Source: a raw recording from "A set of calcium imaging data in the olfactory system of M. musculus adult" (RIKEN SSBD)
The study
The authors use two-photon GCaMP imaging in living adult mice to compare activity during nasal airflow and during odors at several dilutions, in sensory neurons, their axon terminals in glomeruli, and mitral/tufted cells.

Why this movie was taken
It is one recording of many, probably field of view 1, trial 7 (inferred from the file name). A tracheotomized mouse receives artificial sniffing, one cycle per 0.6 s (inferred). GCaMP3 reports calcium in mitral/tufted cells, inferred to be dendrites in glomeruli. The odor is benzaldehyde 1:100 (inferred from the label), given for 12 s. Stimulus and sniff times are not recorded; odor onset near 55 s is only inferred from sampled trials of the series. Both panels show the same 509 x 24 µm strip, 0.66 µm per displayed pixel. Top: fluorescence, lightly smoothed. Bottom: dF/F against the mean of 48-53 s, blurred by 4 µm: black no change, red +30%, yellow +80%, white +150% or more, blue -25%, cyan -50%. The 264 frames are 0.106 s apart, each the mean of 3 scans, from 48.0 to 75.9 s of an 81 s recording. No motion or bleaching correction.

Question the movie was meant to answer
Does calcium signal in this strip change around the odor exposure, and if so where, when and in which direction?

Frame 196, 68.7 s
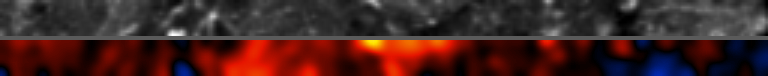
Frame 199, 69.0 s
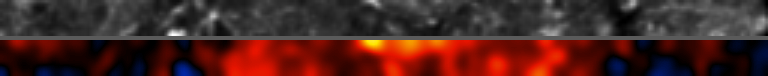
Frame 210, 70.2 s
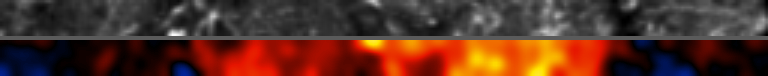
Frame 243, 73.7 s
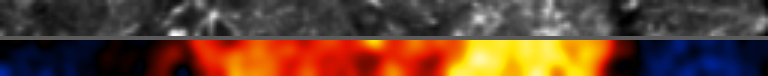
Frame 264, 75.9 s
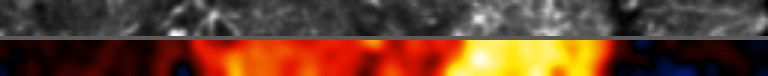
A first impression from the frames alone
The late pulses come about half a sniff cycle away from the odor-period pulses. Frames and notes: during odor the territories crest within about 0.1 s of each other. From 69.1 s the strong stretch crests in the troughs of the opposite end, which keeps nearly its pre-odor timing. Inference: with a 0.6 s period, a 0.3 s shift can be a delay or an advance. The notes favour longer latency at low concentration. Alternatives are residual vapour carried back over the epithelium during reverse flow or the pause, a switch between tufted and mitral timing, or a largely tonic drive that each fresh-air inhalation briefly lowers. The last fits the shallow modulation (about 15-25%) on a high mean. Phase carries odor information in the bulb, so a flip within one glomerulus is worth resolving.

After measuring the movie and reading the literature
Odor afterglow pulses opposite to the sniff
After a 12 s odor ends, one patch of a mouse's smell centre lights up again for many seconds, and in all four repeats from what appears to be one animal this second signal rises and falls with each artificial sniff almost half a cycle out of step with the signal seen during the odor; why is not known.

What cannot be tested comes first. There is no sniff record, odor measurement, other dilution or sniff period, nor an axon-terminal movie here, so the cause of the effect is open.

The observation itself is real. The strongest stretch responds to the odor, falls nearly to rest about one second after the odor signal collapses, then brightens again until the movie ends. Both periods carry a 0.6 s ripple. During odor its crests come about 70-105 ms before those of the opposite end; afterwards they come 255-273 ms behind, in that end's troughs. On a fixed clock the stretch moves by 265-276 ms, about 0.45 cycle, in 4 of 4 trials and in 60 of 60 small bins each time. The opposite end moves by only 68-90 ms, in 0 of 64 bins beyond a third of a cycle. That end is a fair clock after odor, though it runs late during odor.

Raw-data handling does not explain it. Sniff-locked movement is within error, scan start falls at different sniff phases, and synthetic traces averaged over three scans give no false flip. Analysis settings change the value only within 244-297 ms.

Other stretches complicate the story. The middle one flips in 151 of 214 usable bins, but light spilling from the strong stretch could produce that. The right one ends nearly opposite the clock end without any after-response, and this is not spill. Yet it is weak, was already late before odor, and only 77 of 182 of its bins move by a third of a cycle. A fourth stretch has an after-response with no clear reversed ripple. After-response and reversal therefore do not always go together.

I favour, at about 0.4, a sustained after-response that fresh-air inhalation lowers. Reversed phase is there at once and stays while the signal grows several-fold, and clean-air suppression is known (PMC6597857). Against it, ripple does not follow the mean, and the wave shape cannot separate dips from peaks. Odor carried back in reverse flow fits as naturally and cannot be excluded. Longer latency at low concentration is less likely: the shift far exceeds the roughly 62 ms of PMC7378796, although a small drift does go the expected way.

The nearest opened papers describe odor-shifted phase (PMC7378796) and lasting OFF responses (PMC13066794). What may be new is the near-half-cycle difference between the two responses of one stretch. The likely source, Iwata and colleagues 2017, could not be read, and all trials appear to be from one mouse.

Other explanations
1. Residual odor carried back over the epithelium in the reverse or pause phase, about 0.25. Fits half a cycle naturally; cannot be excluded, because the record does not say whether artificial sniffing is one-way or two-way.

2. Residual vapour giving long-latency, low-concentration responses, about 0.2. For: absolute S phase moves 21-47 ms earlier as the late signal grows, 4/4 trials, and 21-25 ms later as the odor response falls in the three trials and 16 ms in trial 9. Against: relative to L the post-odor drift is only 2-31 ms; 270 ms is far more than the roughly 62 ms odor-related timing change of putative mitral cells in PMC7378796; the reversed phase is present from the start.

3. Mitral versus tufted handover, about 0.1. All 60 bins move together, so no separate sub-structures were seen, but dendrites of both types mix in a glomerulus.

4. Motion, scan locking, saturation, frame averaging, detrending or a changed sniff clock, about 0.03. A first-order calcium filter can lag at most 0.25 cycle, so indicator kinetics alone cannot give 0.45 cycle (inference).

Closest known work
Nearest opened: PMC7378796. Sniff-locking of mitral and tufted cells; putative mitral cells peak at 207 ms after inhalation with odor versus 269 ms before, and putative tufted cells hyperpolarize just after inhalation. Same: odor changes sniff phase. Differs: about 62 ms, odor period only in the passages read, no after-response.

Others, opened in part:
- PMC13066794: persistent OFF responses in mouse mitral/tufted glomerular dendrites, anticorrelated with ON responses. Same: long after-responses. Differs: here one stretch has both; no sniff-phase analysis in the passages read.
- PMC6597857: artificial inhalation; clean-air inhalation suppression in some cells. Same: possible mechanism. Differs: no reversal after odor reported in the passages read.
- PMC8059884: tonic, weakly respiration-coupled glutamate drive in some glomeruli.
- PMC4672005: response timing depends on concentration and adaptation.
- PMC6397952: cells responding to concentration decrements.

Not opened: Iwata et al. 2017 (no PMC id found), the likely source.

Left as new, if the source does not show it: an about 0.45-cycle shift between the odor response and the after-response of the same stretch.

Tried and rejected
- Motion: at most 0.03 px, within error.
- Scan-locked rhythm: start phase differs between trials.
- Chance phase: off-frequency null.
- Pixel mixture: 60/60 bins in S, 0/64 in L.
- Averaging and detrending: synthetic no-flip traces give 0±9 ms.
- Spill of S light into R: rejected. Spill into M: NOT rejected; predicted mean rise 0.61-0.83 F0, observed 1.07-1.18.
- My earlier claim that neighbouring stretches share the flip: withdrawn. Only M does clearly, and it may be spill.
- Ripple growing with the mean: not found.
- Dips versus peaks: not decidable.
- A check stopped at a plotting error after the trial 7 numbers; repeated in a check.

